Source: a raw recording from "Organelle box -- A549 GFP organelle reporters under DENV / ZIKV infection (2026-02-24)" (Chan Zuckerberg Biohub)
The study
Live human lung adenocarcinoma A549 cells, each well carrying one GFP-tagged organelle marker, are imaged in 3D every 6 h on a spinning-disk confocal. Wells are uninfected, or infected with Dengue or Zika virus. With this marker there are 17 uninfected, 9 Dengue and 9 Zika fields.

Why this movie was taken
It is one field of an uninfected control well (A4), part of a collection made to compare organelles with and without infection; it was not chosen for what it shows. Left: GFP-tagged ATG101, a marker for autophagosome formation sites, as a maximum projection that may not span the full cell depth (gamma 0.7, fixed contrast; the brightest parts can saturate). Right: label-free phase of the same field, one plane, reconstructed from brightfield. There are only 4 frames, at 0, 6, 12 and 18 h after the first; cells can move, divide or detach unseen in between. 0.352 µm per pixel. There is no separate nuclear or membrane channel, and no correction for bleaching, drift or focus. Filming began a few hours after virus was added to the infected wells; this well received none.

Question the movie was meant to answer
Without virus, how are the ATG101 signal and the cells' shape, number and arrangement distributed, and do they change over 18 h?

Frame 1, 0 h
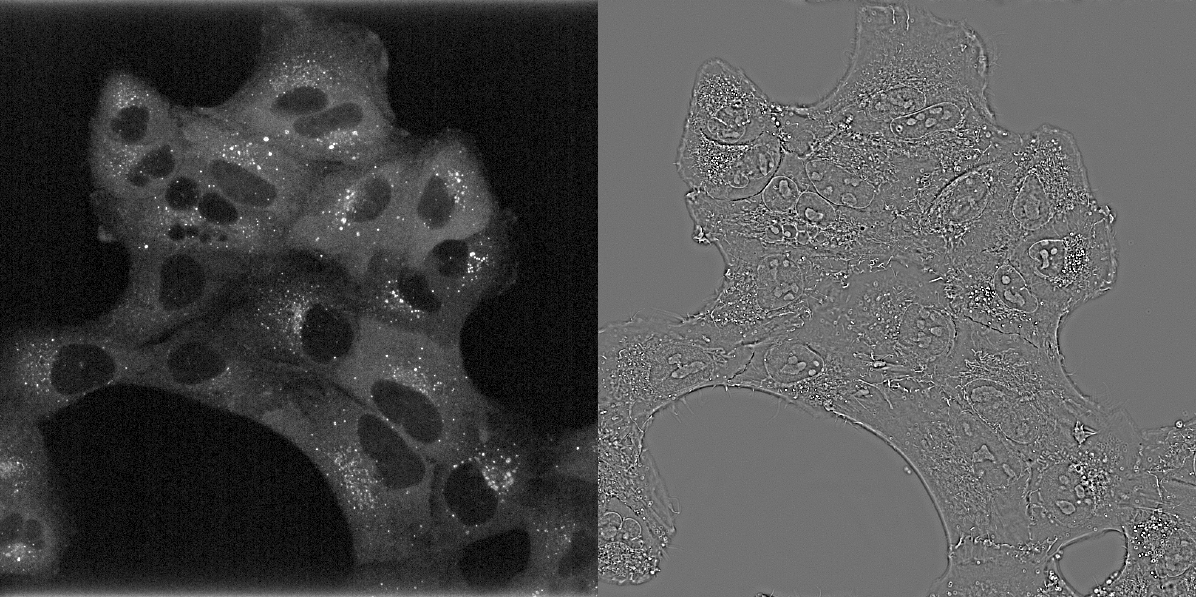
A549 cells are epithelial tumour cells that spread into cohesive islands and continually recycle cytoplasm by autophagy. ATG101 partners with ATG13 in the ULK1 complex, with FIP200. In other work, this complex moves from the cytosol to sites next to the ER when nutrient or stress signals relieve mTORC1 inhibition, and there helps start the phagophore. Individual assemblies last only minutes (about 3 min for ATG13, PMC7138195), so frames 6 h apart sample the puncta population rather than follow single events. Without virus, this well tests how far the marker and the island vary on their own.

The cells hold most ATG101 as a diffuse cytosolic pool, largely excluded from nuclei, with puncta concentrated beside the nucleus, often on one side. Cells differ in both pool and puncta, probably reflecting expression level as well as autophagic state. Fine puncta fit basal initiation sites; the largest could be clustered sites, aggregates or autofluorescent lysosomes, especially where phase shows dense perinuclear granules.

The island is subconfluent, covering a little over half the field, and well spread, with nucleoli visible and no obvious rounded mitotic cell. Its smooth, concave free margins suggest edges under tension between adhesions. One upper-left cell has several small GFP-excluding bodies beside two larger nuclei. In phase the bodies have sharp outlines and several hold a nucleolus-like inclusion, so they are probably micronuclei rather than vacuoles.

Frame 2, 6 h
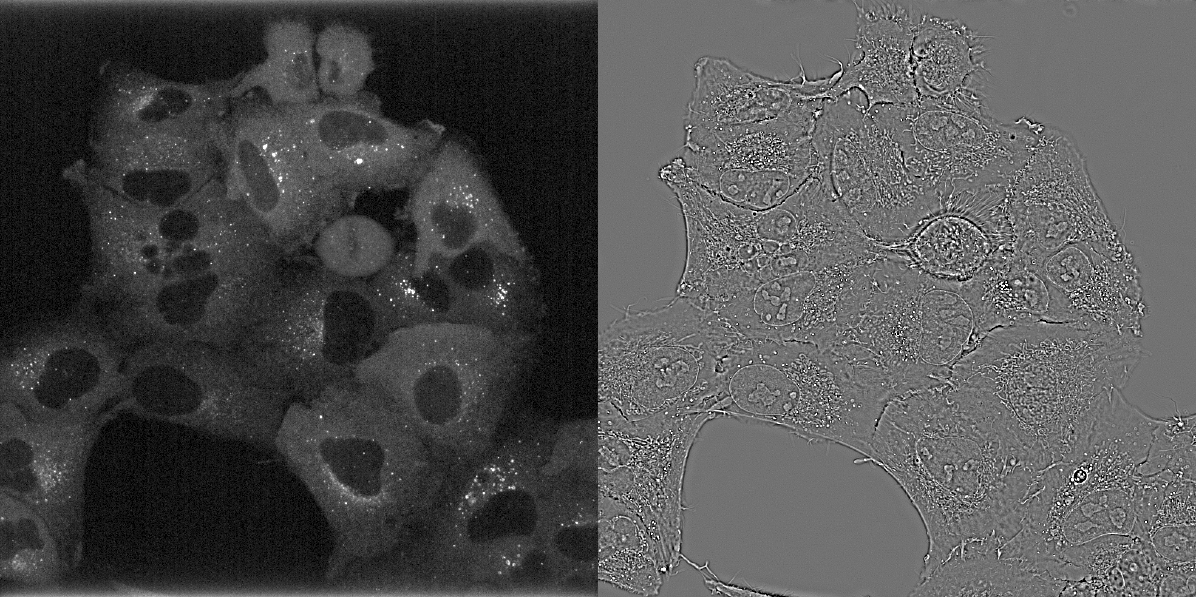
The island has gone on proliferating: one central cell is now in mitosis, and a pair of compact, rounded neighbours at the upper margin has probably just divided. The central cell has rounded up on retraction fibres, and its ATG101 fills the cell except for a narrow central bar, as expected if the nuclear envelope has broken down and chromosomes are aligned on a metaphase plate seen edge-on. It holds a few faint puncta and none as bright as those in its neighbours. In other work, ATG13 puncta are repressed in mitosis by CDK1 (PMC7138195), though another study found CDK1 phosphorylation of ULK1 and ATG13 supports mitotic autophagy (PMC7282624); the thicker cell body could also mask puncta. The rounded pair, with small nuclei, already has some bright puncta.

Interphase cells nearby keep their one-sided juxtanuclear clusters, so the sites are probably replenished there, or the brightest are long-lived aggregates or lysosomes. Across the island, however, bright puncta have thinned by roughly a third per cell area while the diffuse pool is nearly unchanged. Some cells lose most of their bright puncta and others none, so uniform bleaching fits poorly; stress from the start of imaging may have been easing, but nothing here reports it.

The cells have also spread and rearranged, filling the concave right margin, narrowing the lower gap and closing a small hole at the lower right. The small bodies persist in the upper-left cell, which fits micronuclei.

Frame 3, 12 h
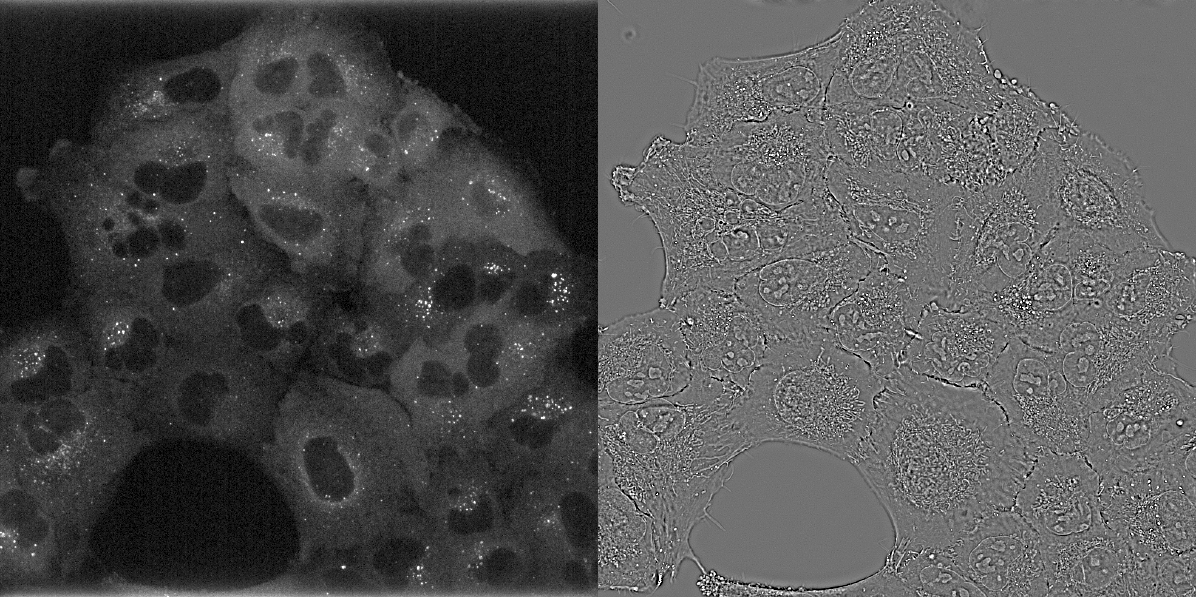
The island now holds clearly more, smaller cells: roughly a third to a half more nuclei than at 6 h. A549 cells double about once a day, so division alone would need to be clustered in time; cells moving in, for instance at the lower right, probably contribute. The bright cell right of centre, with one smooth nucleus at 6 h, is probably now the two-cell patch in its place, although failed cytokinesis could look similar. The rounded mitotic cell has gone; it probably divided and respread, but I cannot assign its daughters. The rounded upper pair seems to have flattened into neighbours of matching ATG101 level, supporting recent division.

Many nuclei have become lobed or deeply indented. Several that look like close pairs are, in phase, one horseshoe-shaped nucleus curved around an ATG101 cluster, so lobing alone does not mark daughters. The hollow probably holds the centrosome region, where granular organelles also gather. In the likelier daughter pairs, clusters lie on opposite outer sides. If they are daughters, initiation sites or inherited lysosomes gather there within hours of mitosis, so a sparse mitotic array need not last.

Cells have closed the cleft above the former mitotic cell and bridged the lower gap, whose rounded margin fits tension along its edge. The upper-left cell keeps its small bodies, several with nucleolus-like inclusions, still favouring micronuclei. Puncta remain heterogeneous, and their overall density is much as at 6 h.

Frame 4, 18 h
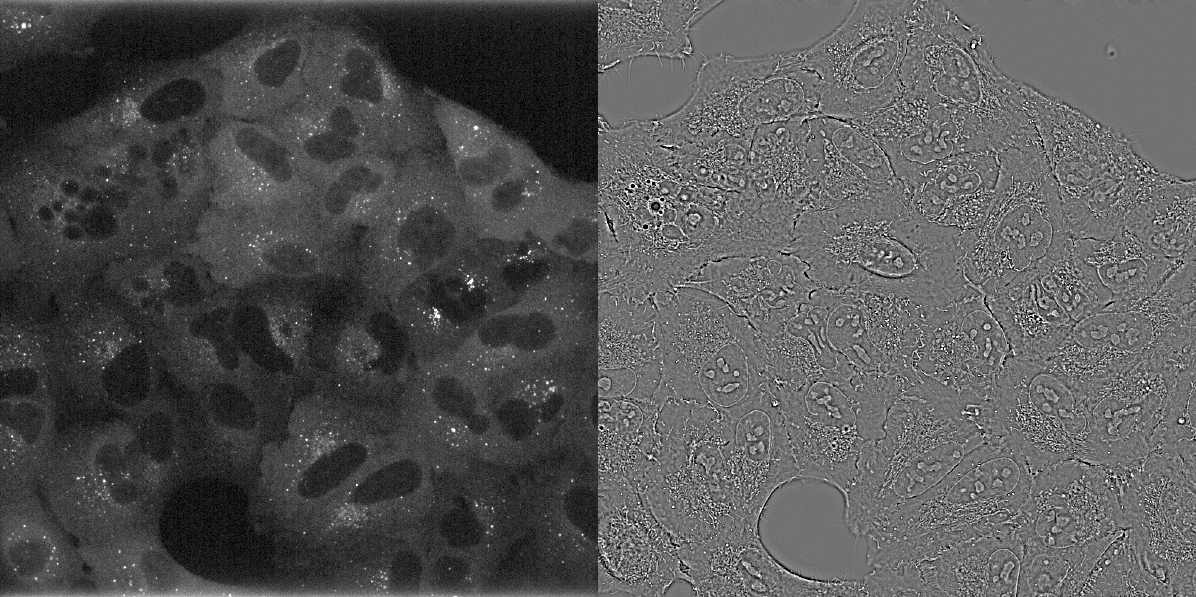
The island is still growing toward confluence, by division and by spreading, and cells now cover nearly nine tenths of the field. The large cell bordering the lower gap, with one puncta-ringed nucleus at 12 h, has been replaced by two elongated, parallel nuclei of matching ATG101 level; with an apparent boundary between them in phase, they are probably daughters. Their puncta lie mainly on opposite outer sides, like the earlier pairs.

Cells have narrowed that gap to about a third of its former area, probably by crawling plus contraction of its smooth edge, and have filled the left margin. A separate cell or island has come into view at the upper left.

Many nuclei remain lobed or curved around their puncta cluster, so this shape is common in interphase here. The upper-left bodies form a larger cluster. Several still have outlines and nucleolus-like inclusions, so micronuclei remain the better reading; the small dark vesicles that phase now shows among them are separate, probably vacuoles or other vesicles, and may mean this cell is stressed. Two neighbours beside it also have nuclei split into several lobes or small bodies.

Tight ATG101 clusters persist right of centre, while many cells show only fine puncta. Puncta density is about that of 12 h, so crowding has not visibly induced autophagy initiation, though puncta cannot measure flux.

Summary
These A549 cells keep a basal autophagy-initiation machinery while their island grows. Throughout, interphase cells keep most ATG101 in a diffuse cytosolic pool, largely outside nuclei, with puncta often gathered on one side of the nucleus. In other work, such puncta mark ULK1-complex assembly beside the ER and last minutes (PMC7138195), so each frame samples a fresh population, although the brightest clusters could be aggregates or lysosomes.

At 0 h the island was subconfluent, with concave free edges. By 6 h a central cell had rounded in probable metaphase with few puncta, a compact upper pair had probably just divided, and bright puncta had thinned. By 12 h the field held more, smaller cells, many with lobed or indented nuclei; the mitotic cell was gone and the upper pair had apparently respread. By 18 h a large cell by the lower gap had been replaced by two probable daughters, and the gap had shrunk to a small, smooth-edged hole. Division, spreading and probably immigration filled the field.

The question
The movie answers partly. All four frames show the same kind of ATG101 distribution: a diffuse pool, fine scattered puncta and juxtanuclear clusters, varying strongly between neighbours. The diffuse level stays within about 15%, but bright puncta per cell area fall by roughly a third from 0 to 6 h and then hold nearly steady. Two other uninfected fields, one from another well, also decline, with most or much of the fall in the first 6 h. This therefore looks like a drift of the uninfected cultures or the imaging that any virus comparison must allow for. The puncta stay equally sharp, so gross defocus is unlikely, but changing cell thickness, a projection that may miss some depth, or fading of puncta alone is not excluded. Cell number and arrangement clearly change: cover rises from about 57% to 67, 78 and 88% of the field, and nuclei in view roughly double, with most cells flat and tightly packed at the end. Clear mitotic rounding appears only at 6 h. Division rate, movement into the field, cell loss and autophagic flux cannot be resolved from one field at 6 h spacing.

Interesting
1. The metaphase-like cell at 6 h has no bright ATG101 puncta, while interphase neighbours keep clusters and the probable new daughters already have some. This fits reported repression of ATG13 puncta in mitosis and recovery after division (PMC7138195), but rounding may mask puncta. The stage is fairly secure; the restraint is a guess from one cell. Minute-scale 3D imaging with a DNA dye, and FIP200 or WIPI2 staining, would test it.

2. Puncta clusters sit in the hollow of indented nuclei, especially from 12 h, and on opposite outer sides of probable daughter pairs at 12 and 18 h; a close parallel pair shows the same at 0 h. The centrosome–Golgi–lysosome region may both gather the puncta and shape the nucleus. The geometry is clear; lineage and cause are inferred. Lineage tracking with centrosome and lysosome markers, plus nocodazole, could show what positions the clusters.

3. The upper-left cell carries small GFP-excluding bodies beside larger nuclei in every frame, a larger group by 18 h, assuming it is the same cell. Phase shows outlines and nucleolus-like inclusions in several, so they are probably micronuclei, perhaps from a faulty mitosis; separate dark vesicles join them at 18 h. Because this happens without virus, fragmented nuclei alone should not be read as infection. DNA, lamin and LAMP1 labels would confirm the identities.

